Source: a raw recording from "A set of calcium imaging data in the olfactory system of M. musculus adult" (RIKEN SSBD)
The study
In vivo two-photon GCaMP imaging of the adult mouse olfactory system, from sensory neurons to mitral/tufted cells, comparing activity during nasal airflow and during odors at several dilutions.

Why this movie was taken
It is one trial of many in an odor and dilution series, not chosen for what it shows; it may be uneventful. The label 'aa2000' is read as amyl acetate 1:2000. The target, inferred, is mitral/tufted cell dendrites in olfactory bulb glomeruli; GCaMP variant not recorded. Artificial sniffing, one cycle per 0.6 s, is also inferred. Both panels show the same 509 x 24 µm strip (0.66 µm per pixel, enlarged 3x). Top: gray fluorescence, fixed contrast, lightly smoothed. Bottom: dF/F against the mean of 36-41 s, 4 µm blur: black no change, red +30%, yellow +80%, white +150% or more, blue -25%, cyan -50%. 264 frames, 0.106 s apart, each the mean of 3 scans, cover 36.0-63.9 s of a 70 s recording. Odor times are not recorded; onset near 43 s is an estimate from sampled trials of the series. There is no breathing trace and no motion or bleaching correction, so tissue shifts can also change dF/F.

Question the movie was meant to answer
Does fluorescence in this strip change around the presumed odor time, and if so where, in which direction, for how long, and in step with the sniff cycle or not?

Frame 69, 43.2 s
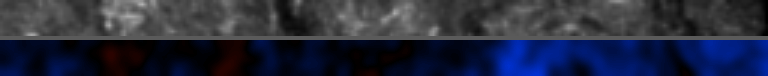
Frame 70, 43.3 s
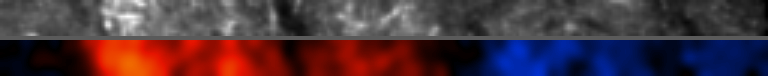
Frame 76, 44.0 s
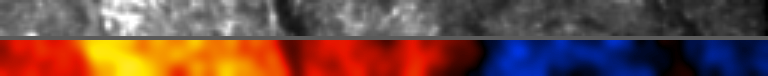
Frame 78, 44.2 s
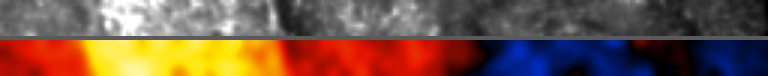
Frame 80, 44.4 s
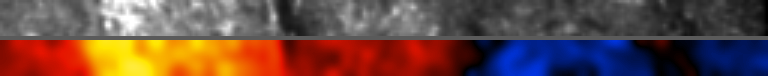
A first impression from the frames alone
Suppression starts about one sniff before any glomerulus in the strip is excited. Seen: calcium beyond the second border is already clearly low at 43.1 and 43.2 s, while the other tufts stay near baseline until the steep rise at 43.3 s. Known: interglomerular inhibition usually follows receptor drive. Inference: the excited glomeruli in view cannot have started this low. Candidates are a faster or more sensitive glomerulus outside the strip, receptor neurons silenced by the odorant, or a small airflow change at valve switching that lowers mechanosensory drive before odor arrives. The airflow option predicts the same dip in blank trials. The onset is gradual and overlaps a normal trough, which limits confidence.

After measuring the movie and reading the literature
One glomerulus dims one sniff before others brighten
In one recording from a mouse's smell center, one patch had already dimmed about one sniff before its neighbors lit up to the odor, but a single trial without odor timing or breathing records cannot say whether the odor, the airflow or chance caused it.

What could not be tested comes first. This is one trial in one movie, with no valve time, breathing trace, blank or repeat. It can show the order of events, not their cause. The order holds in one of the two places named; the far end fails, since its last-sniff fall is matched by 7 of 20 falls without odor and disappears within noise once drift is fitted.

Most territories in the strip rise and fall with each artificial sniff, about every 0.60 s. The main territory is excited with a fitted onset of 43.26 s, although one edge may begin at 43.21 s. In the territory beyond the second border, the sniff rise due at about 42.95 s nearly vanishes. Its near half is at -20 to -23% by 43.1-43.2 s, already its mean for the odor period (-20%). The fall from the previous sniff (0.129) exceeds 0 of 20 failures to match it: no non-odor sniff pair fell as much. The result survives changes of baseline and appears in 10 of 10 columns. The main territory rose normally in that sniff. Lateral shift was about 0.2 raw pixel at most; focus was not tested. The excerpt shows only 11 baseline sniffs, so rare similar dips could be hidden.

Several measurements limit the claim. A slighter decline starts near 42.1 s. After the odor, one of 11 sniffs was as low in raw terms, on a lower baseline. The neighboring mid territory shows large unstimulated falls. The early low lacks the spatial pattern of the odor-period low. At odor offset this territory begins to recover in the very sniff in which the main territory fails to rise, giving no sign of a lower threshold.

I infer that the early loss is tied to the stimulus event (about 65%): an early odor front silencing receptor neurons (28%), an unseen glomerulus (12%), or an airflow change at valve switching (25%). Chance waning remains serious (31%). The first reader's inference that excited glomeruli in view cannot have started the low is sound on timing; the proposed causes are untested.

The later suppression is ordinary: mitral/tufted suppression usually accompanies reduced glutamate input (PMC8059884), and early glomeruli suppress later ones within a sniff (PMC12236928). Only the one-sniff lead was not found in print, and the probable source paper could not be read. Aligning blanks and dilutions to valve time would decide it.

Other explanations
1. Chance waning of airflow-driven activity, merging with odor suppression that began with excitation (31%). For: weak sniffs occur without odor (rises 0.055, 0.020, 0.056 at 57.3, 60.3, 62.7 s), the slight decline from 42.1 s, large unstimulated falls in the mid territory, ordinary spatial pattern. Against: 0 of 20 non-odor steps as large.
2. Odor front one sniff early silencing receptor neurons (28%). For: specific, abrupt, continuous with suppression. Against: pattern not odor-like; at offset R1 begins recovering at 55.3-55.5 s in the same sniff in which main fails to rise, so no lower threshold is evident.
3. Airflow change at valve switching (25%). For: pattern like ordinary lost drive; small dips of the same sign in main and left. Against: those dips are within noise and main's sniff rise was normal, so it would have to act selectively.
4. Unseen earlier glomerulus inhibiting this one (12%). Cannot be tested in this strip.
5. Motion, focus or other optical artefact (4%). Lateral shift too small; focus untested but would have to spare the neighbors.
6. Ordinary trough only. Rejected: the preceding peak is missing.
7. Inhibition from glomeruli visible in the strip as cause of the early part. Rejected on timing; possible for the later suppression.

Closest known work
Nearest opened: PMC8059884 (passages). Suppressive mitral/tufted calcium responses nearly always accompany suppressed glutamate input. Same: suppression during odor, attributable to reduced input. What is left as new: only the order, suppression in 1 territory leading excitation in its neighbors by about a sniff; the passages read do not compare these onsets.
PMC12236928 (passages opened): mitral/tufted cells of later-activated glomeruli are suppressed by earlier-activated ones, over tens to hundreds of ms within a sniff. Same: unseen early glomeruli could suppress others. Differs: suppression follows excitation.
PMC6597857 (passages opened): artificial inhalation; inhalation-linked odor suppression is rare, and suppression occurs with clean air too. Differs: no lead over excitation in the passages read.
PMC7335155 (passages opened): antagonism in receptor neurons, with inhibitory responses noted in glomeruli. Differs: mixtures, sensory axons.
PMC13116878 (abstract opening only): glomerulus-specific basal activity, partly airflow-driven.
Inagaki et al. 2020 and Iwata et al. 2017: not opened, known from reference lists only.

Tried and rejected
Ordinary trough: rejected. Lateral motion: too small; a first registration in a check failed on a library argument and was redone. Baseline choice and linear trend: the territory's dip survives, the far end's does not. Prediction from other territories: they explain 16% of R1 variance outside the odor; remaining dip -0.077 to -0.186, non-odor minimum -0.086. Odor-specific spatial signature in the early dip: not found. Greater sensitivity at offset: not seen. AR(1) simulation (0 of 300) assumes stationary noise and was not used alone.

Could processing make it? Averaging 3 scans blurs time by about 0.1 s, less than the lead. Gamma and the unsubtracted detector offset change size, not order. The 4 µm blur affects only the color panel; these traces use the gray panel. Projection: none reported. The excerpt is the main risk: only 11 baseline sniffs are shown, and the first 36 s, which could hold similar dips, are not available.

